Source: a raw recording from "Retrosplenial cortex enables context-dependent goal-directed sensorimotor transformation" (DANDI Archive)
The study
Thirsty head-fixed mice learn to lick for water within 1 s of a 3 ms deflection of one whisker, but only during one of two background noises, which alternate every 20 trials. Licking after a 10 ms tone is always rewarded. The study asks how context changes cortical activity between sensation and movement.

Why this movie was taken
It is one of many recordings in the collection, not chosen for its content. Awake mouse RD056, GCaMP6f in layer 2/3 excitatory neurons (line inferred). One widefield panel shows left dorsal cortex through the cleared skull as dF/F; brighter means more population calcium, but blood volume also alters brightness. No haemodynamic, motion or bleaching correction was applied here. Single cells are not resolved. Anterior right, lateral up, midline along the bottom; the top right corner is outside the brain. Each frame averages 15 raw frames (0.15 s); 0-29.85 s; 27.8 µm pixels before 2x enlargement. Brown noise (whisker rewarded). Whisker 2.9 and 10.9 s (first licks ~3.2, ~11.2 s, water); no-stimulus trial 17.6 s (no lick response); tone 25.4 s (lick ~25.7 s, water). Other movements are unlisted. Approximate positions (x from left, y from top, %): whisker S1 (36,42), whisker S2 (34,26), auditory (26,18), tongue/jaw S1 (61,41), tongue/jaw M1 (74,52), anterolateral motor (80,66), whisker M1/M2 (70,81), retrosplenial (43,90).

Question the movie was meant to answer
Does brightness across dorsal cortex change around whisker, tone and no-stimulus trials or at other times, and if so where and when?

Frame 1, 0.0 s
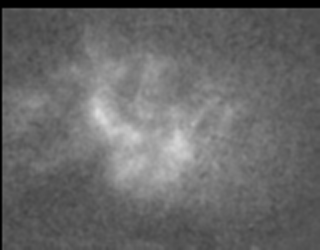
The layer 2/3 excitatory neurons of this left dorsal cortex report their pooled calcium through GCaMP6f, so each patch of brightness sums the spiking and neuropil activity of many cells, blurred by the indicator's slow decay. In other work, a whisker deflection reaches whisker S1 through brainstem and thalamus, spreads within tens of milliseconds to S2 and whisker motor cortex, and can then recruit tongue/jaw motor areas if the mouse licks. The tone enters through auditory cortex. Here brown noise makes the whisker rewarded, so the trials probe how sensation is turned into licking. Frames of 0.15 s will merge the first steps of that relay.

Before any listed stimulus, the cortex is already unevenly active. Signal is highest in a band along the posterior-medial edge of whisker S1 and in a patch farther anterior and medial, probably limb or trunk S1, with weaker signal between them. Retrosplenial cortex is dim, and the tongue/jaw and frontal motor areas show no distinct focus. This probably reflects spontaneous activity or unlisted whisking or body movement. The thin oblique streaks are probably vessels, a reminder that blood volume contributes. One frame cannot show whether this pattern is rising or fading.

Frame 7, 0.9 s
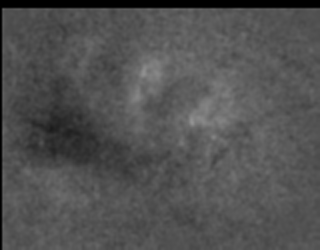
The spontaneous episode was ending, but its areas peaked in sequence before going quiet. The band along whisker S1 was already fading by 0.2 s while the medial patch, probably limb or trunk S1, peaked, then dimmed over about 0.4 s. A separate population at the auditory position rose from 0.2 s, was strongest near 0.3 s and had nearly gone by 0.8 s. No tone is listed here, so spontaneous network activity, an unlisted sound or movement-related input are all possible. The decline partly reflects GCaMP6f's own decay, so spiking probably fell sooner.

Cortex behind whisker S1, probably visual or parietal, darkened abruptly near 0.3 s and stays dim, now as a band reaching medially. Its quick onset suggests reduced population activity, though blood volume could contribute to its persistence. Weak signal remains near tongue/jaw S1 and between it and whisker S1, with no distinct frontal motor focus. The cortex is therefore not at a flat baseline before the whisker trial.

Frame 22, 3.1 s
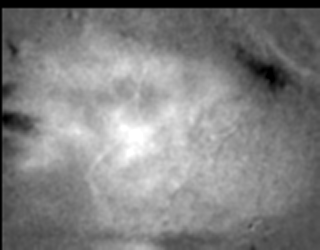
Touch has already passed through whisker cortex, and most of the left dorsal cortex is now strongly active, about 0.3 s after the deflection and around the listed first lick. At 3.0 s, in the first full frame after touch, two small populations brighten together: one just medial to the marked whisker S1 centre, one near S2. The same pair answers the whisker in another recording of this mouse, and whisker deflection evokes these two foci in other work (PMC8285666), so this is probably the sensory response. A focus just in front of the S1 site was already growing in the frame spanning the deflection, so part of the S1 signal may be spontaneous.

By 3.1 s calcium rises broadly, strongest medial to whisker S1 and through limb S1, probably combining touch with arousal and early movement, including licking. Tongue/jaw M1 brightens without a separate focus. Sharp vessels and dark marginal patches indicate brain motion, and a calcium-insensitive GFP mouse brightens by a similar 1–2% at frontal and medial sites around licks, so those rises are weak evidence of firing.

Before the stimulus, a medial patch, probably limb or trunk S1, brightened at 1.2 s, then the dim posterior cortex became active by 1.7 s, weakened, and recovered by 2.4–2.7 s. That reversal argues against a slow blood-volume change as the main cause of its earlier dimness.

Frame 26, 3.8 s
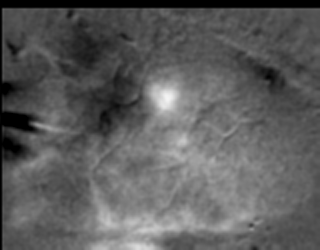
Licking and water delivery are now probably driving the cortex more than the whisker touch itself. At 3.3 s, just after the listed first lick, calcium surged to its maximum across somatosensory cortex medial and anterior to the marked whisker S1 position, probably limb and orofacial S1. Its timing suits feedback from licking and body movement, although touch-evoked activity may persist within it.

By 3.6 s this surge had collapsed into two foci. The medial one, probably forelimb S1, fades further, while the lateral one, between whisker S1 and tongue/jaw S1, stays bright at 3.8 s. It has held steady while its surroundings fell, so those neurons, probably representing the lip or snout, are likely still firing. Tongue/jaw M1 shows no separate focus.

Whisker S1 and the cortex toward S2 and auditory cortex have become distinctly dark. Reduced firing is possible, but delayed blood-volume increase could also produce this, and sharpened vessel edges suggest motion. The medial margin near retrosplenial cortex reaches its brightest level of the trial, but a calcium-insensitive GFP mouse brightens about as much there around licks, so this need not be firing.

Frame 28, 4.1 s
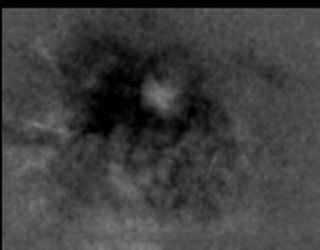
The cortex is leaving its lick-related state. Somatosensory signal sinks below its earlier level, while frontal motor cortex settles to an even, intermediate level. The decline begins around whisker S1 and by 3.9 s has reached limb S1, where the weak medial focus is lost. By 4.1 s it encircles the probable lip or snout representation and includes the cortex near tongue/jaw S1. That focus dims only modestly at first, then sharply, yet stays above its surroundings, so its neurons may still receive licking input, or their calcium may simply be decaying.

GCaMP6f decay explains the fall, but less easily the deep undershoot. The darkness covers much of the cortex that surged at 3.3 s, about 0.8 s earlier, which fits a delayed blood-volume rise absorbing light. Calcium-insensitive GFP mice in the same task also darken here after rewarded licks, along branching vessels and by at least 2%, so blood can account for the depth; post-activity suppression could still add to it. Sharp vessel edges and marginal dark patches largely disappear while whisker S1 darkens further, so motion is unlikely to be its main cause. The medial margin dims as those edges fade, suggesting that motion contributed to its earlier brightness.

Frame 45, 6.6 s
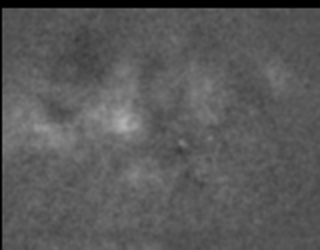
Sensory cortex recovers from its post-lick undershoot while local bouts of activity resume. The probable lip or snout focus is gone by 4.2 s and joins the darkest region, which by 4.5 s lies over limb and orofacial S1. That dark region then fades over about 2 s, a pace that fits lingering blood volume, post-activity suppression or both. Whisker S1 climbs back from its darkest level to an intermediate one between 4.4 and 4.8 s, so fast for blood volume alone that renewed firing or release from suppression probably helps.

Activity flares in probable trunk or limb S1 from 4.2 s, strongest near 4.4 s, with spots near S2 and beside whisker S1 at 4.5 s. It then moves to the medial edge of whisker S1, peaking at 5.4 s, weakening, and reappearing at 6.6 s. No stimulus is listed, so self-generated whisking, continued licking or spontaneous activity could drive it. At 5.7 s auditory cortex brightens while posterior cortex darkens, repeating the pairing seen near 0.3 s and hinting at a recurring network state. Posterior cortex is active again by 6.6 s, and the frontal motor areas show no strong focus.

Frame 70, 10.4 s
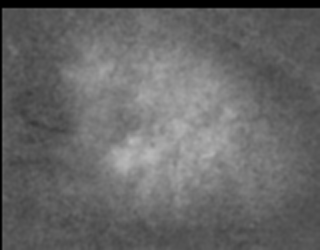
Somatosensory cortex has entered a broad active state about 0.5 s before the next whisker deflection, so a touch-evoked or lick-related response cannot explain it. At 10.4 s calcium is raised from near S2 and auditory cortex through orofacial and limb S1, strongest in probable trunk or limb S1, with only a weak extension toward frontal motor cortex. Whisking, body movement or a spontaneous arousal shift could drive it. The rise takes at most about 0.6 s, too fast for blood volume alone.

Until then, activity had been moving between regions. Posterior cortex flared at 6.8–6.9 s while auditory cortex was dark. The focus beside whisker S1 gave way to darkness by 7.2 s and briefly returned at 7.6 s; auditory cortex flared at 7.8 s, and by 8.4 s posterior and orofacial cortex were active on either side of a dim whisker S1. Sharp vessel edges at 7.8 and 9.2 s suggest brain motion, probably from body movement. Posterior activity lasted to about 9.3 s, lapsed near 9.6 s, recovered at 9.9 s, then darkened by 10.2 s as the auditory–S2 region brightened. The two regions thus move apart repeatedly, in either direction.

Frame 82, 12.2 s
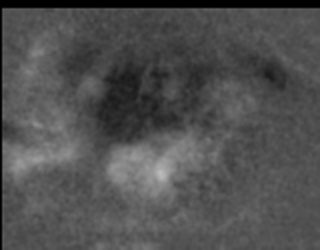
The second whisker trial has run through a faint touch response into a lick-related surge much like the first. At 10.9 s, just after the deflection, the whisker S1 and S2 sites brighten slightly together on top of ongoing posterior and S2 activity, and S2 grows further by 11.1 s. This is the pair seen at 3.0 s, so it is probably touch-evoked, though weak. Posterior cortex and S2 were active together beforehand, which weakens the opposition I proposed.

By 11.3 s, just after the listed first lick, calcium rose across somatosensory and frontal motor cortex, with an intense focus between whisker S1 and tongue/jaw S1. Its return at the same trial phase supports a lip or snout representation driven by licking or water, though delayed touch activity could contribute. It persisted through 11.6 s as its surroundings fell, leaving a second, probable forelimb focus by 11.8 s. Tongue/jaw M1 again has no separate focus; vessel edges suggest movement, which may inflate the frontal and medial brightening.

At 12.2 s the lateral focus has collapsed into darkness that began near whisker S1 by 11.7 s, consistent again with blood volume, suppression or both. Limb S1 stays active, and posterior cortex, which fell during the surge, is active again, so recovery is regional.

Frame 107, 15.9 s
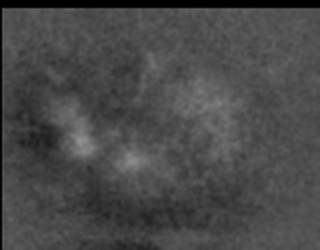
Sensory cortex clears its second post-lick undershoot and returns to regional bouts with no listed stimulus. The darkness deepens at 12.8 s over orofacial S1, then by 13.3 s covers the area near tongue/jaw S1 and the limb S1 that was active at 12.2 s. It has largely gone by 14.1 s. Its dark, branching vessel-like pattern and its lag behind activity favour a blood-volume increase, though motion may sharpen the vessels and suppressed firing could add to it.

As it clears, auditory and posterior, probably visual, populations become strongly active together at 13.8–14.1 s, so the opposition I proposed is not a fixed rule. Auditory cortex quiets first; posterior activity continues at 14.7 s, when a compact focus appears medial to whisker S1. At 15.4–15.6 s calcium rises briefly across whisker, limb and trunk S1, to about 2% at its peak; vessel edges sharpen and the medial margin brightens with it, so a body movement probably drives this rise and motion inflates it. It collapses within 0.3 s. By 15.9 s posterior cortex is dark, leaving small foci behind and medial to whisker S1, with weak signal near tongue/jaw S1. The medial cortex toward retrosplenial has also dimmed, and frontal motor areas show no distinct focus.

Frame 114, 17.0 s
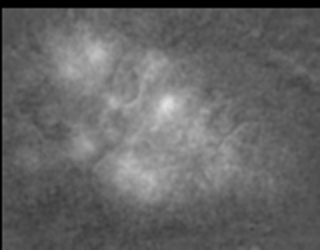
Sensory cortex moves from a quiet lull into a broad, probably movement-related active state before the no-stimulus trial at 17.6 s. Posterior cortex falls silent first: its focus is gone by 16.1 s, and darkness deepens there at 16.2 s as the trunk or limb S1 focus fades. By 16.5 s auditory cortex and, separately, whisker S1 brighten beside this darkness. The auditory-posterior opposition therefore recurs, though it is not obligatory. With no deflection or tone listed, whisking, an unlisted sound or spontaneous activity could drive them.

Sharp vessel edges at 16.8 s indicate brain motion, probably from body movement, following whisker S1's rise. By 17.0 s activity spans somatosensory cortex, with a strong focus at the probable lip or snout representation and another in trunk or limb S1, while posterior cortex partly recovers. The orofacial focus thus does not require a listed rewarded trial; unlisted licking or facial movement may engage it. Frontal motor areas brighten only weakly.

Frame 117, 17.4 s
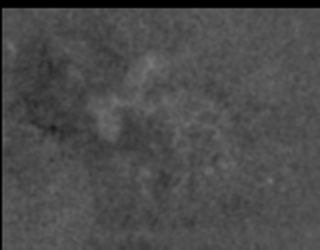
The broad active state ends within about 0.4 s, leaving sensory cortex mostly quiet about 0.2 s before the no-stimulus trial. The populations drop out in sequence. The probable lip or snout focus goes first, losing its peak by 17.1 s along with the sharp vessel edges. Auditory cortex and trunk or limb S1 hold on through 17.1 s, fade by 17.2 s and are nearly gone at 17.4 s.

Firing probably stopped early and GCaMP6f decay shaped the rest. The orofacial loss is fast enough that motion may have inflated its earlier peak. In both lick trials that focus outlasted its surroundings, so its brevity here weakens my suggestion of unlisted licking and better fits a short facial or body movement.

Weak signal persists at whisker S1 and in a patch lateral to the lost focus. Cortex behind auditory cortex darkens, from suppression, blood volume or both, while the medial margin toward retrosplenial recovers from its 17.2 s dimming. Frontal motor cortex settles to an even, intermediate level.

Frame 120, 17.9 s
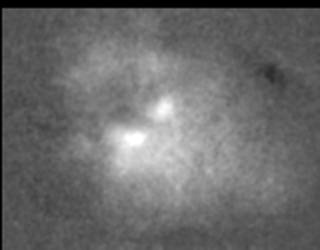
Somatosensory cortex launches another broad surge around the no-stimulus trial, with no listed touch, tone or lick response to explain it. At 17.6 s only small patches in trunk or limb S1 and near auditory cortex are active, while posterior cortex darkens. By 17.7 s calcium rises across limb S1 and a compact focus ignites medial to the marked whisker S1 position. At 17.9 s that focus is intense, the probable lip or snout focus has caught up, and weaker activity reaches auditory/S2 and frontal motor cortex. Whisker S1's marked centre stays comparatively dim.

Limb and facial feedback from an unlisted movement is the likeliest driver; spontaneous arousal could contribute. The rise is too fast for blood volume alone, and vessel edges fade as the signal peaks, arguing against motion as its main source.

The surge resembles the broad response at 3.1 s, so that stage cannot by itself identify touch or lick preparation. It lacks the paired whisker S1 and S2 onset seen after both deflections: its first focus lies about 0.3 mm farther anterior and medial, without a compact S2 partner. The lip or snout focus apparently requires neither whisker deflection nor water.

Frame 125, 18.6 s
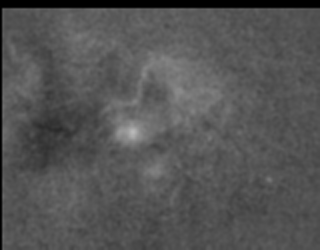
The broad surge is dissolving into small regional populations, with no sign of sustained lick-related activity. The probable lip or snout focus disappears by 18.0 s, while limb S1 stays strong and its peak shifts anterior-medially, perhaps as different body parts drive input. Limb S1 then fades by 18.3 s, leaving broader activity near tongue/jaw S1 and a separate auditory patch, both largely gone by 18.6 s. The lip or snout loss seems too abrupt for GCaMP6f decay alone, so I was too quick at 17.9 s to discount motion in that focus.

By 18.5 s the compact focus medial to whisker S1 brightens again and holds as its surroundings fall, pointing to renewed local firing, spontaneous or movement-related. Posterior cortex darkens deeply after little preceding activity there, favouring suppression over a local activity-driven blood-volume rise, though blood volume could contribute. Limb S1 has not shown the deep post-lick undershoot, but it could still develop.

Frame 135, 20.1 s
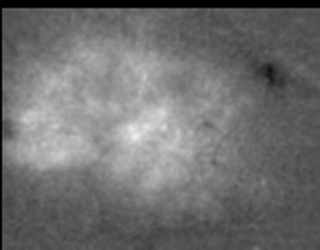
Sensory cortex passes activity between small populations, then enters another broad active state with no listed stimulus. By 18.9 s the compact focus beside whisker S1 gives way to a patch near S2 and auditory cortex and two foci in probable trunk or limb S1. These hold through 19.1 s, then fade as posterior, probably visual, cortex becomes active by 19.4 s. Its swing from deep darkness to sustained activity within about 0.8 s favours released suppression over slow blood-volume clearance.

Between 19.8 and 20.1 s, calcium rises across somatosensory, auditory and posterior cortex, strongest medial to whisker S1 and toward the lip or snout representation. Spontaneous arousal or unlisted movement could drive it; a sharp dark spot at the anterior-lateral edge suggests motion. Frontal motor areas brighten little.

Limb S1 never develops a deep undershoot after the 17.9 s surge, so such a surge does not always leave one. Yet that surge reached 2.8% there and stayed above 1% for about 0.75 s, close to the 3.2–3.5% and 0.75–1 s of the lick trials. Its size and length in limb S1 are therefore a poor explanation; licking itself, or the longer orofacial activity that goes with it, may be needed.

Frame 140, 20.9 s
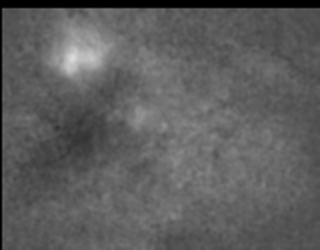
The broad active state collapses in sequence, leaving auditory cortex as the one strongly active population. Posterior cortex fades first while limb or trunk S1 takes over, peaking at 20.3 s and then contracting and disappearing by 20.7 s. This probably reflects the end of a body movement or spontaneous wave, with GCaMP6f decay smoothing the fall.

Auditory neurons outlast it: two small bright spots at 20.3 s merge into a compact focus by 20.6 s, which dims and then brightens again at 20.9 s. Decaying calcium cannot explain that second rise, so firing probably resumed. No tone is listed until 25.4 s, leaving spontaneous activity, an unlisted sound or movement-related input.

Darkness appears at whisker S1 by 20.4 s and shifts into posterior cortex by 20.7 s, so the auditory-posterior opposition recurs. Its early onset favours reduced firing, though after the 20.1 s activity a blood-volume rise could deepen it. A weak focus beside whisker S1 returns at 20.9 s, while frontal motor cortex forms no distinct focus.

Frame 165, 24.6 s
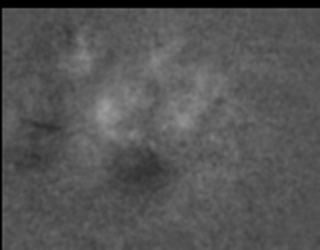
Activity passes from auditory to posterior, probably visual, cortex, then to somatosensory cortex, with no listed stimulus. Auditory neurons fade by 21.5 s as posterior cortex darkens deeply, but by 22.1 s the posterior population is active, peaking near 22.5 s with an intense medial focus. That rapid reversal again favours release from suppression. The handover is not a clean alternation: auditory cortex flares again at 22.2–22.5 s, as strongly as before, while posterior activity is rising, and only then fades. Spontaneous activity, unlisted movement or arousal could drive both.

By 23.4 s posterior activity has largely fallen and a compact trunk or limb S1 focus appears while whisker S1 is dark. By 24.0 s they have swapped: whisker S1 becomes active and holds to 24.6 s, too quick a recovery for blood-volume clearance alone. Trunk or limb S1 stays dark where it had been bright, so delayed blood volume, suppression or both could follow local firing. The persistent dark vessel in posterior cortex also suggests a blood-volume contribution.

About 0.8 s before the tone, weak activity lies near whisker S1, tongue/jaw S1 and auditory cortex, with no distinct frontal motor focus, so the baseline is again uneven.

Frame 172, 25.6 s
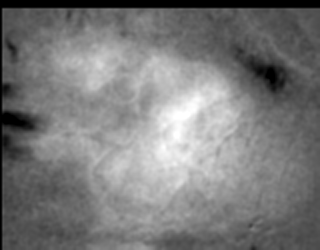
The tone is drawing the cortex from hearing into action, and a sensory stage is visible first. At 25.5 s, in the first full frame after the tone, auditory neurons ignite in a compact focus, strongest of any region. The whisker S1 and S2 pair that followed both deflections does not appear, so the entry point differs with the stimulus. Auditory cortex also flared without a listed tone, so one trial cannot prove causation, but timing and place fit tone-evoked input.

By 25.6 s, around the listed first lick, calcium surges from probable lip or snout cortex into limb S1, filling trunk S1 that was dark at 25.4 s. The lateral peak shifts toward S2, and whisker S1's centre stays dimmer. Lick preparation, early movement and feedback probably combine; sharp vessels and marginal dark patches from 25.5 s suggest movement preceded the detected lick and inflates some contrast. Frontal motor cortex brightens moderately, without a tongue/jaw M1 focus.

Before the tone, a whisker S1 focus intensified, posterior cortex activated as auditory cortex darkened at 24.9 s, and weaker activity spread through orofacial S1.

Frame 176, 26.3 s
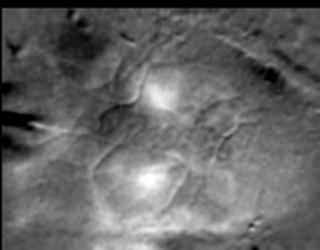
Licking and water now probably dominate the tone response, in nearly the same sequence as in both whisker trials. At 25.8 s, just after the listed first lick, calcium peaks across orofacial and limb S1 as auditory signal fades. The surge then collapses, leaving the probable lip or snout focus, which contracts and dims but still stands out at 26.3 s. Its recurrence after a tone shows that whisker deflection is not needed and strengthens a lick- or water-related origin. Tongue/jaw M1 again forms no focus.

Between 26.1 and 26.3 s a second focus ignites in probable trunk or limb S1 while its surroundings fall. Calcium decay cannot explain that rise, so new firing, perhaps from body movement, is likely.

Auditory cortex, active at 25.5 s, is dark by 26.1 s, fitting delayed blood volume, suppression or both. Whisker S1 also darkens, so this needs no preceding whisker deflection. Increasingly sharp, paired vessel edges indicate motion, which may also inflate the medial margin's brightening.

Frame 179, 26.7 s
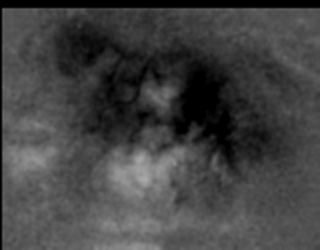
The lick-related state is breaking down into the same post-lick undershoot that followed both whisker trials. The probable lip or snout population stays bright through 26.6 s, even as the sharp vessel edges vanish, so motion did not create that focus and continued firing from licking or water is likely. It then drops steeply by 26.7 s.

Around it, darkness appears in small patches near tongue/jaw S1 at 26.4 s and merges into a deep zone there by 26.7 s, about 0.9 s after the surge peaked. This delay, and the thin dark vessels near whisker S1, fit rising blood volume, with suppressed firing possibly adding to it. The undershoot has now followed all three rewarded licks but neither of the surges at 17.9 and 20.1 s, which had no listed lick, although limb S1 rose almost as far in those. Calcium-insensitive GFP mice darken similarly after rewarded licks, so blood flow linked to licking is the simplest explanation.

Trunk or limb S1 loses its peak but keeps a broader, patchy activity, and posterior cortex stays modestly active. The medial margin dims as vessel edges fade, supporting a motion contribution there. Auditory cortex remains dark.

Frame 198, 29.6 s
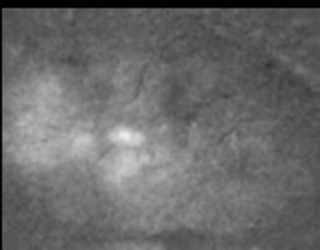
Sensory cortex completes its third post-lick undershoot, then re-enters spontaneous or movement-related activity. By 27.2 s the probable lip or snout focus has collapsed and deep darkness fills orofacial and limb S1. By 27.6 s the lateral part is clearing while darkness deepens in trunk or limb S1, which was active at 26.7 s. Darkness thus follows activity in order, and its slow retreat to vessel-like traces favours delayed blood volume, with suppression possibly adding.

Posterior, probably visual, neurons become strongly active by 27.6 s, their peak shifting anteriorly by 28.2 s. Whisker S1 brightens modestly at 28.7 s as the posterior signal fades, then posterior cortex rises again by 28.8 s. Auditory cortex darkens again from 28.5 s after only a small spot of nearby activity, so suppression probably contributes.

By 29.6 s a compact focus medial to whisker S1 and a patch in trunk or limb S1 ignite as broader cortex brightens modestly, with no listed stimulus. Frontal motor areas again form no focus.

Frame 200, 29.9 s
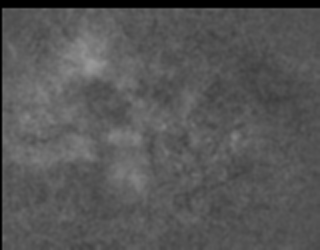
The spontaneous or movement-related episode is brief. Somatosensory and posterior cortex lose most of their signal within 0.3 s, with the compact focus medial to whisker S1 and the trunk or limb S1 patch fading together. The speed fits a short burst of firing followed by GCaMP6f decay. Sharp vessel edges and the brighter medial margin also fade by 29.7 s, so motion probably inflated the 29.6 s peak.

Auditory cortex brightens as the others fall, forming a modest new focus by 29.9 s. Decay elsewhere cannot explain this, so local firing probably rose, though no tone is listed. Posterior cortex stays weakly active, making this a partial handover. Whisker S1 darkens beside it, from reduced firing, blood volume or both. A tiny spot near tongue/jaw M1 follows an earlier vessel-like streak, so it is weak evidence for motor activity.

The movie ends with ongoing regional activity, again showing that strong cortical changes do not require a listed stimulus.

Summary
Layer 2/3 excitatory neurons turn touch, sound and movement feedback into regional calcium signals, on top of strong ongoing activity. In the first full frame after each whisker deflection (3.0 and 10.9 s), whisker S1 and S2 sites brightened together, clearly the first time and faintly the second. Calcium then rose broadly and surged across somatosensory cortex just after the first lick (3.3 and 11.3 s). A probable lip or snout population outlasted its surroundings, then fell into a dark undershoot, deepest about 1–2 s after the surge.

A broad surge also arose around the no-stimulus trial (17.7–17.9 s), without that S1–S2 onset, a lick response or a deep undershoot. At the tone, auditory cortex activated first (25.5 s), followed by an orofacial and limb surge (25.6–25.8 s), a persistent lateral focus and another undershoot (27.2 s). Between trials, auditory and posterior populations sometimes alternated and sometimes rose together. Spontaneous activity and unlisted movement probably drove much of this, while blood volume and brain motion altered brightness. The movie ended with a modest auditory focus.

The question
Partly answered. Brightness changes around every trial: whisker S1 and S2 at 3.0 and 10.9 s, then somatosensory cortex at 3.1–3.3 and 11.3 s; limb and orofacial cortex at 17.7–17.9 s; auditory, then orofacial and limb cortex at 25.5–25.8 s. It also changes strongly without a listed stimulus, as at 0.0, 10.4, 15.4, 17.0, 20.1 and 22.5 s. The S1–S2 pair matches the response in another recording of this mouse and is absent at the tone and no-stimulus onsets, so a whisker response is probable, though it rests on two trials and part of the first S1 focus may be spontaneous. The later broad surge is not specific to touch. Frontal and medial brightening around licks is uncertain, because a GFP mouse without a calcium sensor brightens similarly there. Tongue/jaw M1 forms no convincing focus. The tone's auditory stage rests on one trial, only one context is shown, and blood volume and motion are uncorrected.

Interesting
1. Each stimulus enters through its own cortex, then joins a similar lick-related surge. The S1–S2 pair is strong at 3.0 s but faint at 10.9 s, when cortex was already active, so ongoing state may shape it. I am fairly sure the pair is real, unsure why its size differs. Averaging many trials sorted by prior activity, with face tracking, would test it.

2. A probable lip or snout focus outlasts the surge after all three rewarded licks but is brief at 17.0 and 17.9 s. Its duration may track licking or water contact. I am fairly sure of the recurrence, less sure of its identity. Mapping lip and tongue touch, and comparing dry with rewarded licks, would help.

3. Deep undershoots follow the three rewarded licks, but not the 17.9 or 20.1 s surges, although limb S1 rose almost as far. GFP mice darken similarly after rewarded licks, so blood volume is the simplest cause; added suppression remains possible. I am fairly sure of the association. Isosbestic or reflectance imaging with electrophysiology, matched for surge size and movement, would separate them.

